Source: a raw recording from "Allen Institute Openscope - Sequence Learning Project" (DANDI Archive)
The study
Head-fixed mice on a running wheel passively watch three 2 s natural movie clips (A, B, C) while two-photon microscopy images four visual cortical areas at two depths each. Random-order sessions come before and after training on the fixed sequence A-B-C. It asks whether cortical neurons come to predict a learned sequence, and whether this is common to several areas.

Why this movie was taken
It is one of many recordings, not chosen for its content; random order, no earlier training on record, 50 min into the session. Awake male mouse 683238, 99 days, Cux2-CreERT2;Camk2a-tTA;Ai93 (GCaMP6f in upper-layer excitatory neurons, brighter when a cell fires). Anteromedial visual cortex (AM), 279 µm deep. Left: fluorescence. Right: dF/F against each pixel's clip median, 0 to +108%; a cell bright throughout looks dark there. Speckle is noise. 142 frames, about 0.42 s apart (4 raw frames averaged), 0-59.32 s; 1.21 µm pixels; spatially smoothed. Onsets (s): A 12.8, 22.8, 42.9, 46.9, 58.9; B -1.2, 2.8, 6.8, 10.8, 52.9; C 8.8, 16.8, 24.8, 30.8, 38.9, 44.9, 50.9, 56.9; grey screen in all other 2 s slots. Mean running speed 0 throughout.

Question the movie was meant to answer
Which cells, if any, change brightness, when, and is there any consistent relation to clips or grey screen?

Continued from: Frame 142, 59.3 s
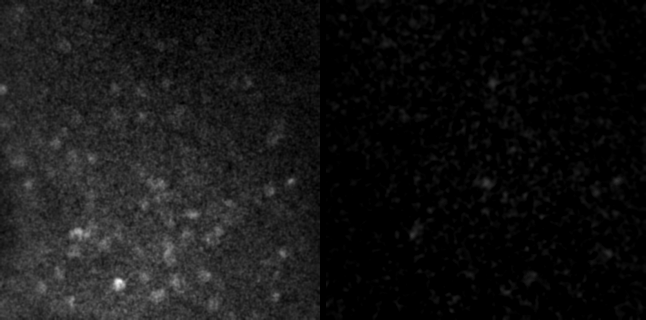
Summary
Excitatory neurons in AM combine visual, cortical and thalamic input with local inhibition, and GCaMP6f reports their recent spiking as a rapid rise and slower decay. Throughout, firing was sparse and passed between small, changing groups. In the first 13 s a group of cells fired around repeated Bs, broadest at 12.2 s; most of it was absent in the last B. One neuron burst during A at 14.3 s, then again in grey at 15.6 s. The longest episode, about 34-39 s, fell mostly in grey: staggered somata and faint neuropil brightened by 35.3 s, then members replaced one another, which suggests recurrent or state-driven input. One of its strongest members burst again late in C (40.4 s). Two cells kept a relation to the clips across the minute: an edge neuron with C, and a distant soma with A and B. Near-silent moments also occurred, around 25 s, at 48.8 s, 50.1 s and 59.3 s. Many other cells fired in only one or two bouts.

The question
Yes for a few cells; most changed brightness without a consistent relation to clips or grey. The edge neuron began firing 0.4-1.0 s into five of eight Cs (8.8, 30.8, 38.9, 44.9, 50.9 s). It was barely raised in the C at 16.8 s, fired only after offset of the one at 24.8 s, and was already active before the one at 56.9 s, rising again just after onset. It started no bout in A or B. The distant soma rose in all five Bs (seen at 0.5-1.2 s) and in the first four As (by 0.2-0.4 s), with a marginal rise in the truncated last A, and stayed quiet in every C and grey slot. Shuffling the clip labels makes chance unlikely for both, allowing for the number of cells tested (p about 0.02 for the edge neuron, below 0.001 for the soma), though one minute is a small sample. In a training recording of this field two days later, the cells at the matching positions again favoured C (strong in three of ten) and early A or B. Other B cells were less stable, and no cell was tied reliably to grey, which held both the long burst and quiet moments.

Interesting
1. One soma responds briefly to two different clips and not to the third, and one neuron prefers C but skips some trials. A feature shared by A and B, or local motion or contrast early in each clip, could drive the first; variable brain state could gate the second. I am fairly confident of the relation, not of its cause. Test: the full session's repeats, with the clips' content in each receptive field, pupil and eye position.

2. The grey-period episode (34-39 s) recruited cells in succession, sometimes close neighbours. It could reflect an internal-state change or shared recurrent input. I am moderately confident it was not a simple offset response, less so about its cause; slight axial motion may contribute to the neuropil signal. Test: compare with pupil, face movements and the other imaged areas, after motion checks.

3. Thin processes brightened with strong bursts but faded before their somata (14.3-14.7, 35.8-36.2, 37.4-37.9 s). Thin dendrites may clear calcium faster, but their lower signal could simply reach noise sooner. Confidence is low to moderate. Test: faster, higher-magnification imaging with normalised decay times.

